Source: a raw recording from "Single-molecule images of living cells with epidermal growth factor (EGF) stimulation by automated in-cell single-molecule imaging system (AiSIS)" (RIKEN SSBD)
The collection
One short movie per well from the inner 60 wells of a 96-well plate, apparently imaged in sequence on one day; 33 wells are available here. In the group's paper on this system, serum-starved CHO-K1 (Chinese hamster ovary) cells expressing human EGFR-GFP were found, focused and imaged automatically, and a robot added EGF (up to 60 nM) or mock solution. There is no plate map, so this well's treatment and the time since any addition are unknown. No addition is recorded during the movie.

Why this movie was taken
It is one field of that plate survey, made to record receptors in living cells. Grey is EGFR-GFP in the basal plasma membrane, seen by TIRF with 488 nm light (label and optics inferred). A spot may be one receptor, a cluster or unresolved neighbours. Single panel, 37 µm across (0.072 µm per pixel); 100 consecutive frames 33 ms apart, 0 to 3.3 s. Brightness was scaled to 8 bits, so it cannot be compared between movies and the brightest spots may be clipped. Frames are lightly smoothed, with fixed contrast, no time binning and no photobleaching correction.

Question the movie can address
How are the EGFR-GFP spots distributed on the basal membrane, and how do their number, brightness and positions behave over 3.3 s?

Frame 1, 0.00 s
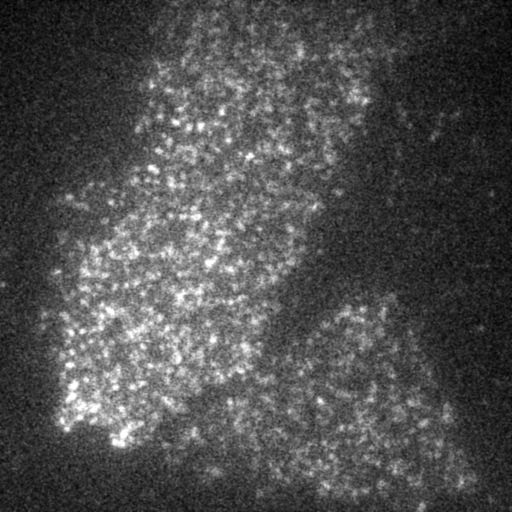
These CHO-K1 cells carry human EGFR-GFP in the membrane pressed against the glass; the parental line is known to have little or no EGFR of its own, so nearly all signalling would run through the tagged receptor. EGFR spans the membrane once and, in other work, diffuses as monomers and pre-formed dimers. EGF binding favours active dimers, whose kinases phosphorylate each other's tails and recruit adaptors such as Grb2; larger, slower clusters form, and many receptors enter clathrin-coated pits. Over 3.3 s, the movie can probe lateral motion, clustering and loss of signal, but not the whole endocytic route.

At this moment receptors crowd the basal membrane of a long cell footprint, possibly two abutting cells, and are dimmer across a neighbouring cell, probably because that cell expresses less, adheres less closely or is lit less strongly. Spots of unequal brightness sit on a diffuse haze, which fits small and larger assemblies among unresolved or fast-moving receptors. The brightest spots gather along the margin at one end of the long footprint, where receptors may be clustered, or membrane may be folded or held closer to the glass. Spots this dense cannot be counted as single receptors, and one frame cannot show whether EGF is bound.

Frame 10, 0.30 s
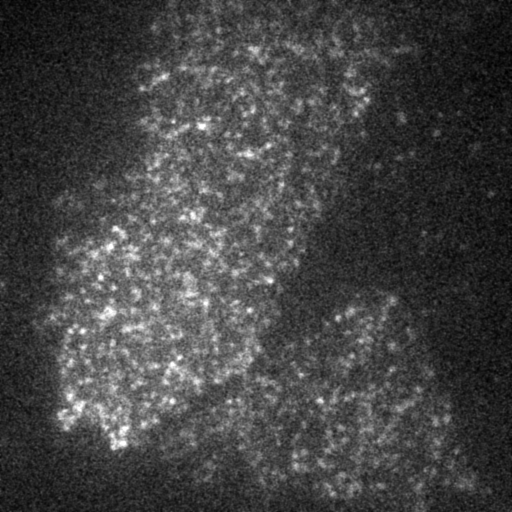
Receptors are rearranging within a basal membrane whose outline does not change, so the movement is molecular, not cell crawling. Much of the fine spot pattern is redrawn within 0.3 s: only about one spot in five is found again within 0.15 µm, though chance alone would match fewer than one in ten. This fits EGFR diffusing at the roughly 0.1-0.3 µm²/s reported elsewhere (0.11 in CHO cells, PMC6650801), which would carry a receptor about half a micrometre, close to the spacing between neighbours here. In a field this dense, merging and splitting spots may be receptors simply passing, so they do not show dimerisation.

A less mobile fraction is also present. The bright groups at the end margin of the long footprint stay in place, as do a minority of interior spots, which favours slow clusters or fixed membrane contours. One bright spot in the upper part of the footprint has held its position since 0.00 s.

Membrane signal has fallen by about 15%, and by the same share in the long footprint and the neighbouring cell. GFP photobleaching is the likeliest cause: coated pits usually take 30-60 s to internalise (PMC2731173), so this loss is not evidence of EGF-driven uptake.

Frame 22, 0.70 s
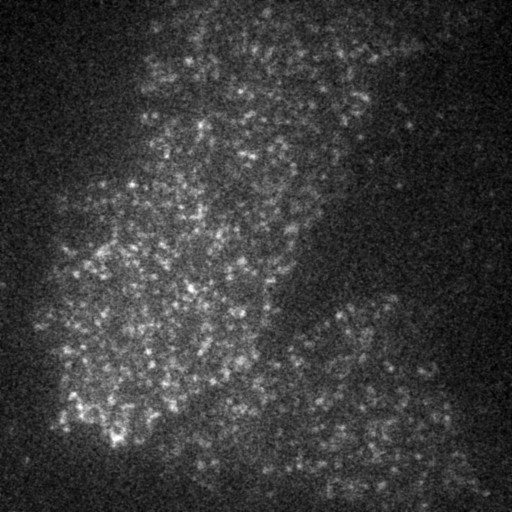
EGFR keeps exchanging positions across an otherwise stationary basal membrane, while its fluorescent pool shrinks. Both footprints keep their outlines, yet most interior spots cannot be matched after 0.4 s, as expected if mobile receptors dominate. The haze thins along with the spots, especially in the upper part of the long footprint, so individual spots stand out better. Progressive GFP bleaching explains this most simply: the spots look sparser because fewer receptors are lit, not because receptors have newly clustered.

The slower fraction persists. A close pair in the upper part of the long footprint remains near its earlier position, and a mid-cell spot holds nearly still from about 0.50 to 0.70 s. These receptors are probably in clusters, coated pits or cytoskeleton-bounded patches, though bleaching and blinking make lifetimes hard to judge. The end margin also stays bright while its individual spots change, favouring a lasting membrane fold or receptor-rich zone through which molecules exchange over one rigid cluster.

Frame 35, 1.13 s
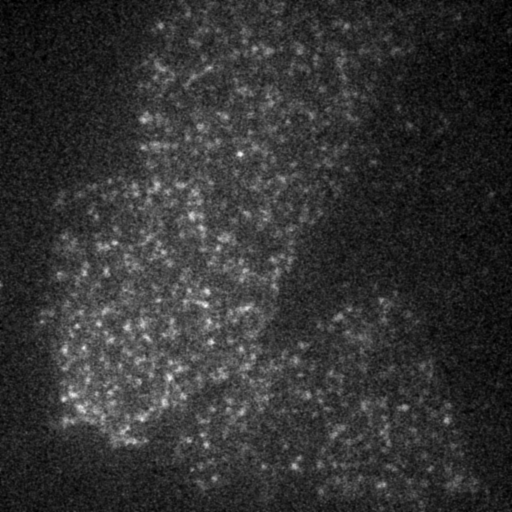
EGFR at the end margin loses its most concentrated signal while receptors elsewhere keep mixing. The brightest group at the margin's tip fluctuates, then falls by about 1.00 s and stays weak to 1.13 s. The margin remains outlined by changing spots. This weakens the idea of one stable cluster there. Bleaching of a few receptors, dispersal, or a slight lift of the membrane could each explain it, but the cell edge itself does not retract.

Receptors in the upper part of the long footprint show how local holding and loss of light combine. One spot holds its place from 0.70 to about 1.00 s and then dims to roughly half by 1.13 s; since it has stood within about 0.1 µm from the start, it is probably a held cluster with some of its light lost. The earlier close pair comes apart differently: one member fades out by 0.90 s, while the other stays lit in place and brightens to a peak at 1.10 s. The fading fits bleaching or escape of one receptor, and the brightening fits a receptor joining or recovering from a dark state at a site that was already occupied.

Continued dimming across the membrane still fits bleaching best, and reveals nothing about EGF binding.

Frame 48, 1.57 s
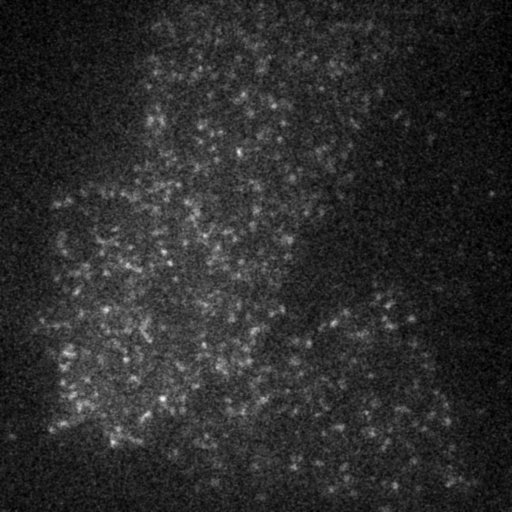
EGFR continues to intermix within still-adherent membranes, and its surviving fluorescence now picks out the cell borders more clearly. A bent row of receptor spots crosses the long footprint, roughly where the denser, brighter lower membrane meets the dimmer upper membrane. It shifts in detail but can be followed through most of this interval. This strengthens the idea of two abutting or slightly overlapping cells, though a fold within one cell remains possible. The neighbouring cell's near edge is also marked by changing spots, so enrichment at edges is not peculiar to the end margin.

Slow sites survive among the mobile receptors. A bright group on the side edge of the lower cell stays near one position from about 1.27 to 1.57 s. The compact upper spot from 1.13 s flickers but never goes dark, holding its place through 1.57 s. The held spot nearby, which had dimmed to about half at 1.13 s, is back to full brightness in place by 1.37 s. Bleaching cannot restore light, so GFP blinking within a small held group, or another receptor joining it, could explain that return. Interior spots grow sparser, consistent with continued bleaching.

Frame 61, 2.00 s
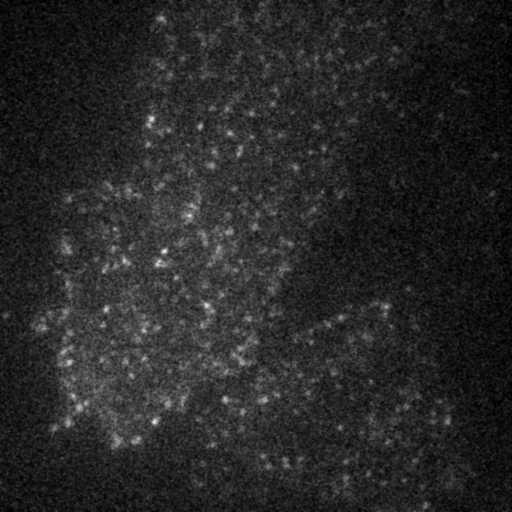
EGFR now divides more clearly into mobile and nearly immobile fractions, because ongoing bleaching has thinned the crowd enough to follow single sites. Near the middle of the lower cell, one bright spot appears by 1.63 s and stays within about 0.2 µm until 2.00 s; free diffusion at the published rates would have carried it roughly 0.4-0.7 µm. A neighbouring site stays bright until about 1.87 s, then breaks into dimmer specks, which fits a small cluster losing lit receptors or letting some escape.

A few dimmer spots barely move through the whole interval. Those receptors may be held in coated pits or by the cortical cytoskeleton, but particles stuck to the glass could look the same.

The neighbouring cell's near edge remains a thin row of changing spots, and the end margin stays receptor-rich without retracting. This again favours exchange through lasting membrane contours. Confinement alone does not show EGF binding, since unstimulated receptors can also pause.

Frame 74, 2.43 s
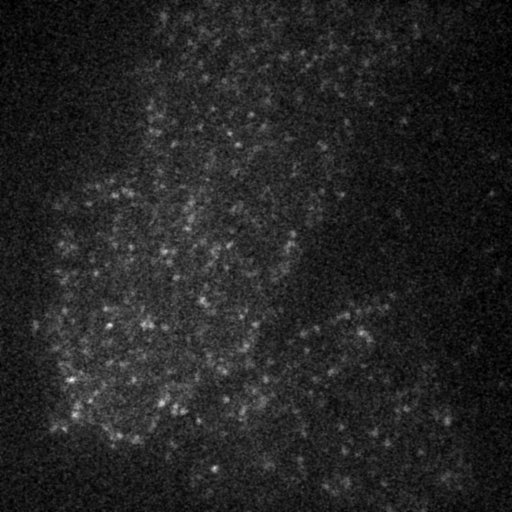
EGFR keeps switching between free movement and local holding, and some held sites lose and regain part of their light without moving. Near the middle of the lower cell, one site drops to a little over half its brightness by 2.17 s, is bright again by 2.23 s within about 0.1 µm of its earlier position, then weakens once more by 2.43 s. Bleaching alone cannot restore signal, but the site never goes dark, so blinking of one GFP among two or more held receptors is the simplest reading. Fresh receptors entering the same trap remain possible; a coated pit or a cortical actin corral could provide one.

Confinement is not always permanent. A second bright site nearby stays nearly fixed until about 2.37 s, then its centre shifts by a few tenths of a micrometre, perhaps as a receptor slips free or different molecules light up. Further toward the side edge, a compact spot appears by 2.20 s, brightens and holds through 2.43 s, probably a newly trapped receptor or small cluster. In the upper cell, the long-held remnant of the close pair goes out within about 0.1 s near 2.07 s, as expected if its last lit receptors bleached or escaped.

The haze keeps thinning over unretracted footprints, still best explained by bleaching rather than uptake.

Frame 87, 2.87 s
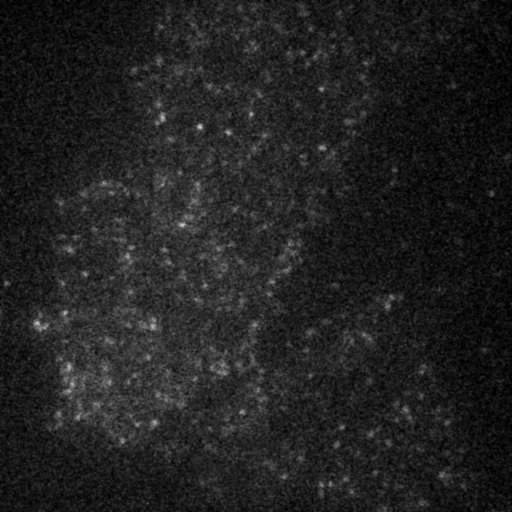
EGFR collects at a small site on the outer side edge of the lower cell, while receptors elsewhere keep mixing. This site is weak at 2.43 s, brightens from 2.50 s by about half, stretches briefly into a short streak at 2.60-2.67 s and remains bright at 2.87 s. Bleaching cannot produce that gain, so receptors probably diffused into a tiny projection or fold, or that membrane settled closer to the glass. The rest of the outline stays put, which argues against general spreading.

Individual holding times differ widely. A very bright spot just inside the end margin peaks at 2.50-2.57 s and is gone by 2.67 s, too quickly for ordinary coated-pit uptake; bleaching, blinking or dispersal of a few receptors fits better. One interior site stays within about 0.2 µm from 2.43 to 2.80 s, losing about half its light early and the rest after 2.80 s, as if more than one receptor had been held there. A nearby group dims by about half at 2.57 s and partly recovers in place by 2.67 s, which fits blinking within a small group or a receptor joining it.

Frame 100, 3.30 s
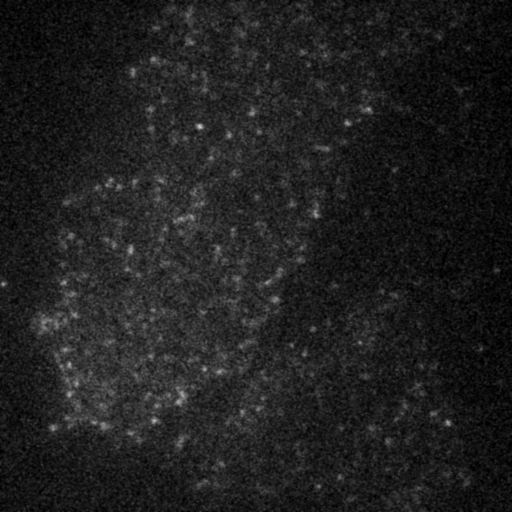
EGFR spreads out within the small side-edge site rather than leaving it, as receptors elsewhere keep mixing. The site's compact spot is bright at 2.93 s, breaks up by 3.17 s and gives way to a broader, patchier group at 3.30 s, yet the site's total signal ends about where it stood at 2.93 s. That total is also close to its value at 0.00 s, although the cell beside it has lost about two-thirds of its light. A patch that does not fade in a bleaching membrane is probably being resupplied with lit receptors, as a projection or fold reaching beyond the illuminated layer would allow; membrane settling closer to the glass is a rival.

In the upper cell, one spot flickers but stays within about 0.1 µm throughout. The same site has been lit there since 0.00 s without overall dimming, where free diffusion at the published rates would give 1-2 µm. It is a held receptor group or a bright particle stuck to the glass; equally still points lie on bare glass beside the cells. Just inside the lower cell's end margin, another site flares at 2.93 s, becomes hard to see, then is lit again in place at 3.30 s, which fits blinking or refilling of a trap.

Spots still line borders that have not moved. Over 3.3 s, this membrane shows mobile receptors, confined ones and steady bleaching, but nothing that reveals EGF binding or uptake.

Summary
EGFR-GFP moves by diffusion in the basal membrane, and local traps hold some receptors back. At 0.00 s receptors crowd a long footprint, probably two abutting cells, and lie more dimly under a neighbour. By 0.30 s much of the spot pattern has been redrawn while the cell outlines stay put, so molecules are moving, not cells. As the lit pool shrinks, slower receptors become easier to follow: a mid-cell site stays within about 0.2 µm from 1.63 to 2.00 s, one upper-cell site is lit in place for the whole 3.3 s, and several held sites lose and regain part of their light without moving. A small side-edge site brightens from 2.50 s, is compact until 2.93 s, then spreads out by 3.30 s without losing total signal. By then the interior has lost about two-thirds of its light, while spots still line the margins. Loss runs at a similar rate in all the footprints (time constant about 1.4-1.5 s), so photobleaching best explains it. In other work, EGF promotes active dimers, slower clusters and coated-pit uptake over longer times; nothing here shows whether EGF is bound.

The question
The movie answers it partly. Distribution is clear: spots of unequal brightness cover the footprints at 0.00 s, densest in the lower cell and brightest at its end margin, and are sparse with margins picked out at 2.43 and 3.30 s. Detectable spots fall by more than half, and total brightness by about two-thirds, compatible with bleaching without new clustering. Positions are mixed: only about one spot in five is found again in place after 0.3 s, but roughly a quarter to a third of the spots visible at any moment belong to sites that last half a second or more, and about two dozen sites stay lit for 2 s or longer. Some of the stillest could be particles, because similar points lie on bare glass. Holding is not a sign of EGF, since unstimulated EGFR also alternates between free, confined and immobile states within about a second (PMC4648588). Early crowding prevents single-receptor counts, and clipping and missing intensity calibration prevent oligomer sizing. Treatment cannot be inferred.

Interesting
1. Receptors along the margins outlast those inside. Along the lower cell's outer edge, the outermost micrometre keeps nearly half its light at 3.3 s, against about a third deeper in; the rim fades at least as fast at first, then levels off after about 2 s. That late levelling suits unbleached receptors diffusing in from the upper membrane, which at published rates would reach only 1-2 µm in 3.3 s, better than initial enrichment. Edge folds could look similar. Confidence is moderate. Test: bleach the basal membrane and see whether recovery starts at the rim.

2. Some held sites dim by about half and recover in place: the upper-cell site at 1.13-1.37 s and again near 2.43 s, and a mid-cell site at 2.17-2.23 s. They rarely go dark, so blinking of one GFP in a small held group is as good an explanation as traps refilled by new receptors. Confidence in refilling is low. Test: image with a less-blinking dye and a clathrin or actin marker, and compare fixed cells.

3. The side-edge site holds spots from 0.00 to 3.30 s and ends about as bright as it began, while the cell beside it fades threefold. It may be a lasting small projection that receptors enter and leave, fed from membrane outside the illuminated layer. Confidence is moderate for a resupplied site, low for its identity. Test: co-image a membrane dye and actin.

